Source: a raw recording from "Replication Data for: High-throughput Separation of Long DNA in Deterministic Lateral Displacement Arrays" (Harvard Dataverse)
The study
The authors drive purified, dye-stained DNA by pressure through PDMS micropillar arrays (deterministic lateral displacement) and test how DNA length, concentration and flow speed affect its sideways displacement. There are no cells or enzymes; motion is passive.

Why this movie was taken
It is one of many recordings made at different pressures and concentrations to compare lateral DNA distributions and stream behaviour over time. Here phage T4 DNA (166 kbp, 23 µg/mL, above the overlap concentration, in 0.26x TE with water as running buffer) is viewed at the array outlet at 100 mbar (mean gap speed about 630 µm/s). Sample enters along one side of the array beside DNA-free buffer; which side is not stated. Flow is inferred to run bottom to top. Grey is widefield fluorescence of YOYO-stained DNA; pillars are unstained (pitch about 18 µm, gaps 2.8 µm, row shift 1/50). 10x, 1.6 µm/pixel; 220 raw frames, 101.7 ms apart, 100 ms exposure, an excerpt from 48.84 to 71.12 s of a 120 s recording. When flow started is unknown. Moving DNA is motion-blurred, pattern motion may be aliased, and single molecules cannot be followed.

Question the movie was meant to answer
Where across the array does the DNA lie at the outlet under these conditions, and does its distribution change over time?

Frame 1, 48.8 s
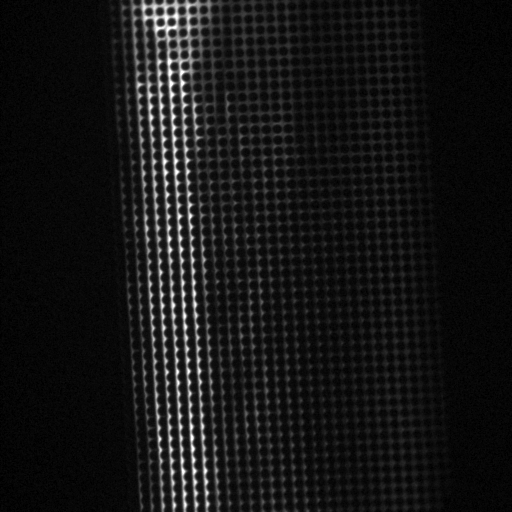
Long DNA is being pushed passively through a pillar array that can sort it by effective size. A T4 molecule relaxes into a micrometre-scale coil, comparable to the 2.8 µm gaps. Because each pillar row is offset by 1/50, a coil too large to follow its streamline is bumped sideways row after row, while smaller objects zigzag with the flow. From the usual empirical rule for rigid spheres, I estimate a critical size near 0.6 µm, so relaxed T4 should be displaced, but DNA deforms. Above overlap, neighbouring coils interpenetrate and give the solution elasticity, which may alter the stream. The test is where DNA exits and whether that position holds.

At this moment the DNA is concentrated in about five lanes near one side wall, with fainter lanes beside that wall. Weak YOYO signal crosses the rest of the array, so some DNA is spread widely. The pillar columns step toward this same wall along the inferred flow, by about 1/45 to 1/50 per row, so bumping would carry DNA here. That fits displacement, but as the entry side is unstated, position alone does not prove it.

Upstream, taking the inferred flow direction, DNA runs as streaks along the lanes. Downstream it also fills the spaces between successive pillars, and a step-edged patch interrupts the dim region. This could reflect elastic, vortex-like flow at high concentration, but one blurred frame cannot establish that.

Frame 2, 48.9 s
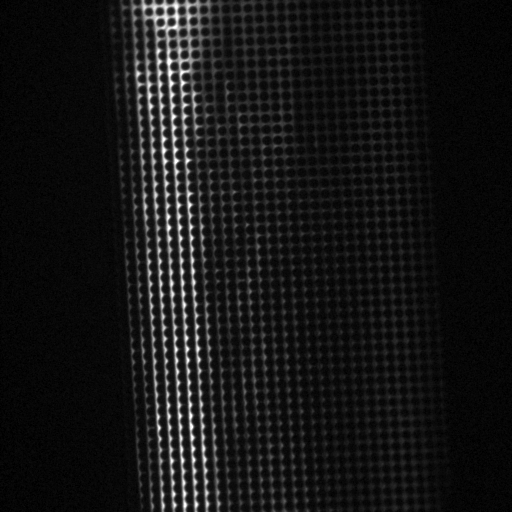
The DNA's lateral distribution holds over this 0.1 s: the same lanes near one wall carry most of it, with the weak spread beyond. What changes is the weaker patch beside them. Its stepped leading edge advances about one pillar row away from the inferred inlet, while its far side edge stays in the same columns.

One row, about 18 µm, gives roughly 180 µm/s. DNA-rich streaks in the lanes upstream move the same way but faster, two to three rows per exposure, about 300–400 µm/s in the dense lanes and near 550 µm/s in the weak ones. Many streaks are longer than a row and stay recognisable from row to row, so this supports the inferred flow direction and makes aliasing unlikely for them. DNA therefore probably flows through the patch's edge, which advances more slowly than the molecules.

As the edge passes, DNA brightens the space between successive pillars. T4 would take many seconds to diffuse that far, so flow must carry it there. The shared, stepped edge suggests many coils moving together, probably through elastic or vortex-like flow coupled between neighbouring gaps, though one interval cannot prove this.

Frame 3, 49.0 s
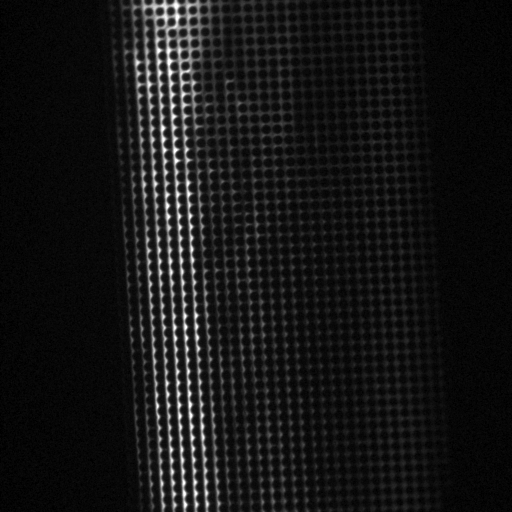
The weak patch advances about one more pillar row in most of its columns and keeps its far side edge, but its step nearest the dense lanes already stays at the row it reached in the last exposure. Two equal steps elsewhere point to steady travel near 180 µm/s rather than flicker, although similar patches arriving one after another could mimic it. The DNA streaks in these lanes move faster than that, so the edge is probably not a fixed parcel of DNA carried along.

In the concentrated lanes, the inner boundary where DNA streaks give way to DNA-filled spaces holds its row, and one bridge of DNA between pillars there stays in place. The dense stream therefore does not share the patch's motion in this interval.

The edge stays sharp, which is informative: passively carried DNA should smear out, since liquid along the lanes moves faster than liquid sheltered between pillars. Probably the elastic solution keeps neighbouring gaps in step, as a travelling wave of concentration and flow through which individual coils pass. Blur hides those coils, so this remains a guess.

The DNA still lies mainly in the same lanes near one wall.

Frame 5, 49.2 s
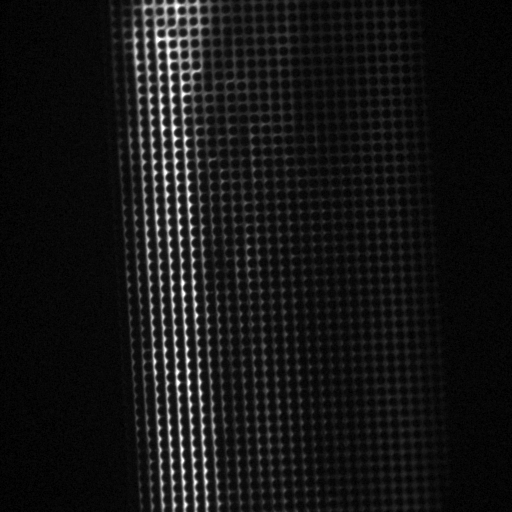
The DNA patch beside the main lanes stops travelling as an intact outline. Its outer part creeps on by up to a row and loses contrast, its step nearest the dense lanes is still at the row it held at 49.0 s, and a DNA-poor notch behind seems to move downstream by more than a row. Only the column next to that stalled step keeps advancing, close to a row per exposure, until it has nearly caught up. Travel near 180 µm/s therefore holds for some columns only. The patch reshapes as it goes, although a new step replacing an old one between exposures could make a moving edge look still.

The persistent far side edge suggests that flow selects which spaces between pillars fill. Relaxed T4 in dilute solution typically recovers from stretching over about a second, whereas the DNA streaks cross a row in well under 0.1 s. Molecules therefore probably reach each gap still stretched, carrying elastic stress from row to row and letting neighbouring gaps switch together.

In the dense stream, DNA-filled spaces also rearrange, yet the main lanes keep their lateral position: local fluctuation without net displacement so far.

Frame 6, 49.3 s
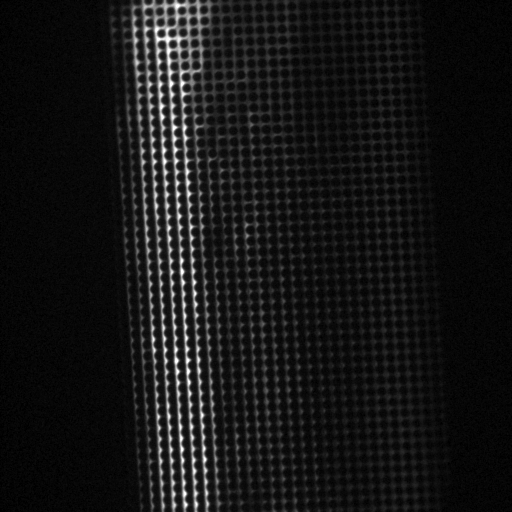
DNA filling is becoming less coordinated beside the main stream, rather than moving downstream as one front. The inner corner of the weaker patch, behind the DNA-poor notch, advances by roughly one and a half rows in the same column, about 250 µm/s, while the step where the dense stream fills its inter-pillar spaces stays put. Parts of the pattern therefore either move at different speeds or are replaced between exposures. The far part of the patch fades further without moving sideways.

One space next to the dense lanes is revealing: a DNA arc that capped the downstream face of one pillar now cups the upstream face of the next, a shift of only a fraction of a row. DNA there is probably caught in slow recirculation between pillars, where a vortex could carry it across the space. Simple replacement by newly arriving DNA would look similar.

The main lanes keep their position, so these local changes have not altered where most DNA travels.

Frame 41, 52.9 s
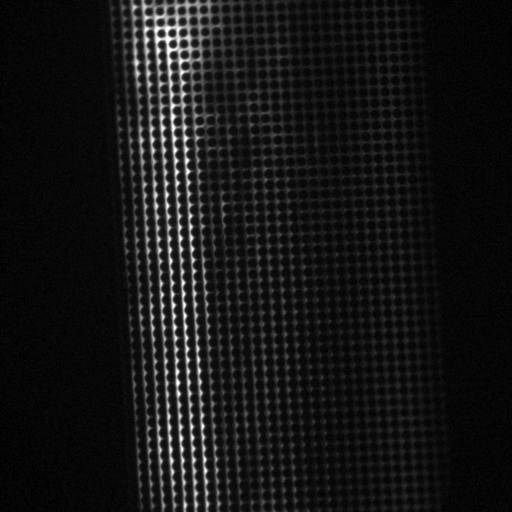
The DNA stream begins to lean toward the near wall while its contents turn over. DNA streaks move along the dense lanes at about 300–400 µm/s, so in 3.6 s they travel well over the 0.8 mm of array in view and most molecules are probably new. The same handful of lanes still carries most of the YOYO signal and the weak spread persists. However, the second-faintest lane on the wall side is now about a third brighter than at the start, while the bright lane next to it has lost roughly an eighth. That is a small redistribution among the outer lanes, not yet a move of the whole stream. A slowly changing feed or flow split could cause it, but nothing here shows which.

The fluctuations also recur in the same region. DNA still runs as streaks upstream and fills the inter-pillar spaces downstream, with stepped, partly filled patches beside the dense lanes. The decline in coordination at 49.3 s therefore looks like a passing phase, not decay of the pattern. Fresh patches probably keep forming as elastic stress builds along the array, though an effect of the nearby outlet could also fix where they appear.

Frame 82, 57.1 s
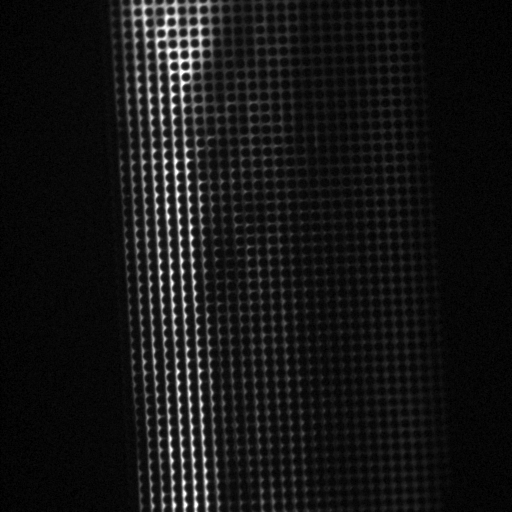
The DNA stream keeps its main lanes near one wall, but DNA continues to build up on the wall side: the second-faintest lane there is now about 60% brighter than at the start and its brighter neighbour roughly a fifth dimmer. The molecules in view have probably been renewed more than once, so the feed or flow path is shifting, not a particular group of coils.

Toward the outlet, DNA fills the spaces between pillars more completely, in a wedge reaching farthest upstream along the stream's inner edge. Its boundary retreats about two rows toward the outlet within half a second, however, so I read the larger wedge as fluctuation.

That boundary then stays at one row for about 0.3 s, while DNA in the lanes just upstream should cross about four rows. Because exposure is nearly continuous, smooth travel would smear the step. The sharp edge therefore favours gaps filling and emptying row by row, with DNA flowing through the boundary. Elastic stress probably triggers this switching; in related arrays, DNA-poor zones between pillars can suddenly take up DNA (PMC10603618). Concentration alone cannot set its location, because the dimmer neighbouring patch fills even farther upstream.

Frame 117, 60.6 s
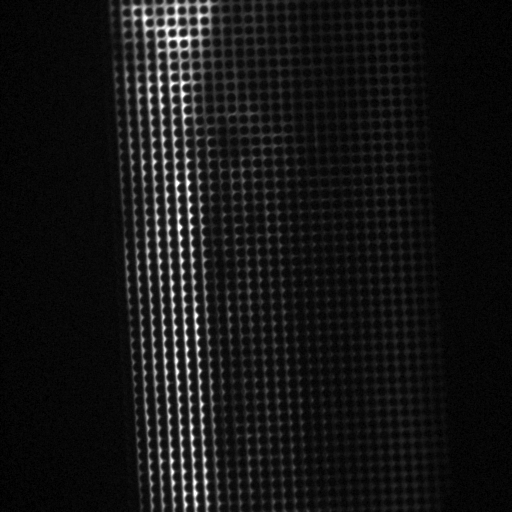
DNA keeps shifting toward the near wall: the second-faintest lane there now carries nearly twice its starting signal and the faintest about half as much again, although the same bright lanes still dominate and the weak spread remains. The filled wedge near the outlet is shorter than at 57.1 s, but the boundary slipped back by two to three rows within the last half second, so I count this as fluctuation, not decay.

Two kinds of motion now coexist. In the lanes nearest the wall, the leading end of a DNA-rich stretch, behind a dimmer segment, advances about six rows toward the outlet in 0.3 s. That is roughly 350 µm/s, matching other streaks in the stream and slower than the nominal gap speed, as expected for DNA averaging narrow gaps and wider spaces. Meanwhile, along the stream's inner edge, DNA bridges between successive pillars stay within about a row. DNA is therefore probably flowing past pockets that hold their state, perhaps through elastic stress or recirculation, though steady refilling would look alike. This refines the 57.1 s note: some concentration changes do ride the flow, while the filling boundary need not.

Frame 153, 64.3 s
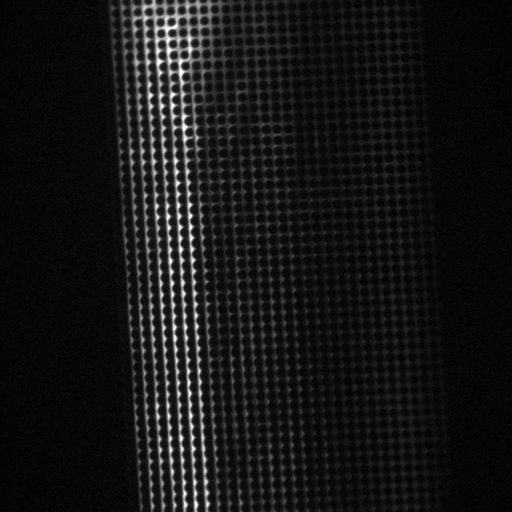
The DNA stream now sits measurably closer to the near wall than at the start: the two faint wall-side lanes have nearly doubled, while the lane at the stream's inner edge upstream has lost about a tenth. The same bright lanes still dominate and the weak spread remains. At its inner edge, the filled wedge tapers farther upstream than at 60.6 s, but in broken pieces, a difference I cannot separate from ordinary fluctuation.

Filling also appears without an attached front. In the last 0.3 s, DNA bridges form between pillars on the stream's inner flank, upstream of the main wedge, and stay in nearly the same rows for at least 0.1 s before filling extends slightly downstream. Nearby, an oblique staircase of bridges holds its row for about 0.3 s, then fades as others appear upstream. Local switching fits this better than simple carriage. Stretched coils probably transmit stress between neighbouring gaps, tilting the staircase, although unseen repeated arrivals could mimic it.

The weak patch still ends sharply at about the same column as at 60.6 s. The flow or an upstream concentration boundary probably sets that limit.

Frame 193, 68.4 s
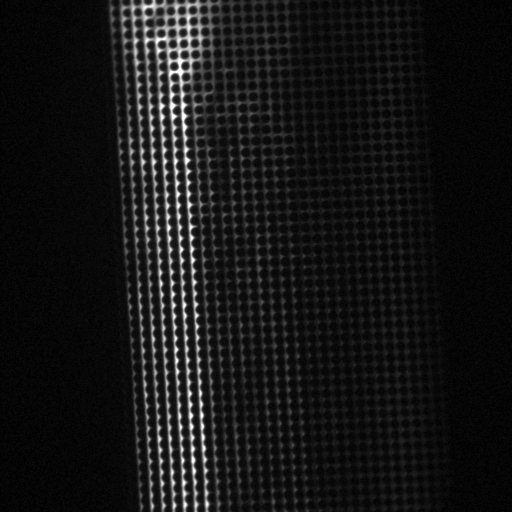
The DNA stream has drifted toward the near wall after almost 20 s: upstream, the second-faintest wall-side lane carries more than twice its starting signal, and the lane at the inner edge has lost about a quarter. Most DNA still runs in the same bright lanes, and the mean position has moved by only about half a lane, so this is slow redistribution rather than a jump. The filled wedge is about five rows shorter along the inner edge than at 64.3 s, but such lengths have come and gone before, so I read no trend in it.

The weaker patch supplies new evidence. Over the last 0.4 s, its boundary retreats toward the outlet by two to three rows at the inner corner and by little or nothing in its outer columns, while DNA streaks at roughly 300–500 µm/s should cross at least seven. Meanwhile the dense wedge's boundary stays within about a row for the last 0.3 s. DNA is therefore probably flowing through both boundaries, with filling set by local elastic stress and each region switching at its own pace; unseen replacement of one step by another could mimic this.

The patch's outer limit is still in about the same column, so switching has not visibly moved that limit sideways.

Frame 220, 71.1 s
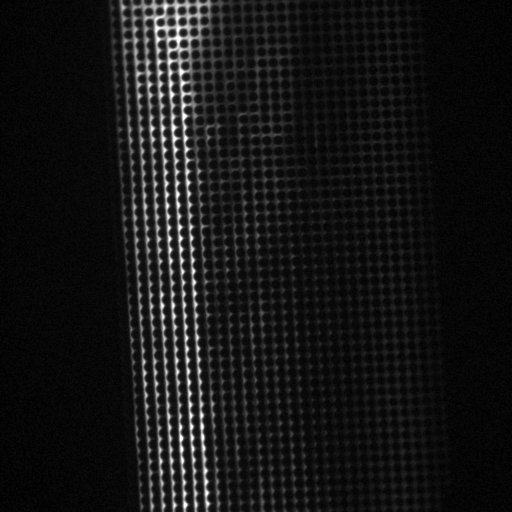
DNA filling at the margin of the stream now shows slow advance and stalling side by side. The weaker patch's stepped downstream edge advances about one row per exposure for 0.2 s, near 180 µm/s, then holds its row for about 0.3 s, with one bridge of DNA between pillars just behind it also fixed. Meanwhile, closer to the dense lanes, an inner corner advances roughly four rows, about 240 µm/s. DNA streaks in these lanes move at about 300–500 µm/s, so even the moving edges are slower than most of the DNA passing them. One patch can therefore alternate between advancing and standing still, and neither behaviour is fixed to particular lanes. Local elastic stress probably decides which applies, though one step replacing another could look alike.

The filled wedge is a little shorter, within its usual fluctuation, and the patch's far limit barely moves. The stream itself has not stayed put: across these 22 s the second-faintest wall-side lane has more than doubled and the lane at the inner edge upstream has lost about a quarter, a net move of roughly half a lane toward the near wall. That is the direction in which the pillar columns step, but without the entry side it still cannot show how far DNA was displaced.

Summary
Pressure drives long T4 DNA coils past offset pillars, which can bump effectively large objects sideways row after row. Here the DNA is concentrated enough for coils to overlap, so the liquid is probably elastic. From 48.8 to 71.1 s, about five lanes near one wall carried most DNA, with a weak spread across the rest. Upstream, DNA ran as streaks along the lanes, at about 300–400 µm/s in the dense lanes and 550 µm/s in the weak spread, leaving DNA-poor spaces between successive pillars. Similar DNA-depleted dead zones are known in other arrays (PMC10603618). Toward the outlet, the DNA slowed in the core of the stream and also filled those spaces.

That filled zone fluctuated without settling. Stepped patches advanced at 48.8–49.0 s, then broke up by 49.3 s. Filling reached farther upstream near 57 s and retreated near 58 s and 65–66 s, always returning to within a few rows. Its edges moved more slowly than most of the DNA passing through them, or stood still. Stored elastic stress probably drives this, but no frame measures stress.

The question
DNA lies mainly in the same lanes near one wall throughout, but its distribution does change. Besides the reversible local filling, the stream drifts slowly toward the near wall. Upstream, the second-faintest wall-side lane more than doubles, the faintest gains about half, and the lane at the inner edge loses about a quarter, a net shift of roughly half a lane over 22 s, most of it between 55 and 65 s. A sister recording at 20 mbar shows no such drift; one at 1000 mbar wanders back and forth by up to two lanes, farther from this wall. In the filled zone, strong signal extends about two lanes farther inward than upstream. The pillar columns step toward the near wall along the flow, so bumping would carry DNA there, but the entry side is unstated and the distance displaced cannot be read. The movie also covers only part of the recording, with unknown flow start.

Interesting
1. Slanted bands cross the filled zone at roughly 100 µm/s. DNA along the lanes in the core of that zone also slows to about 100–200 µm/s, so the bands may be DNA carried slowly, rather than elastic waves crossing faster liquid. I am fairly sure of the slowing, less sure of the cause. Tracer beads imaged faster, in DNA and in a Newtonian liquid of equal viscosity, would separate these.

2. Total DNA signal roughly doubles where filling begins, and the stream broadens. Slower flow would raise the amount of DNA present, while waves may mix coils across lanes, as in related arrays (PMC10603618). The 20 mbar recording also fills toward the outlet, so position in the array may matter as much as speed. Sparse T4 in a second dye, tracked across the boundary, would test for mixing.

3. The drift toward the wall could be slow settling after the pressure was set, changing feed concentration, or a shifting flow split, since DNA-rich lanes run slower than dilute ones and are probably more viscous. I am confident of the drift, not of its cause. Recording from the start of flow, with tracer beads in the buffer stream, would tell.

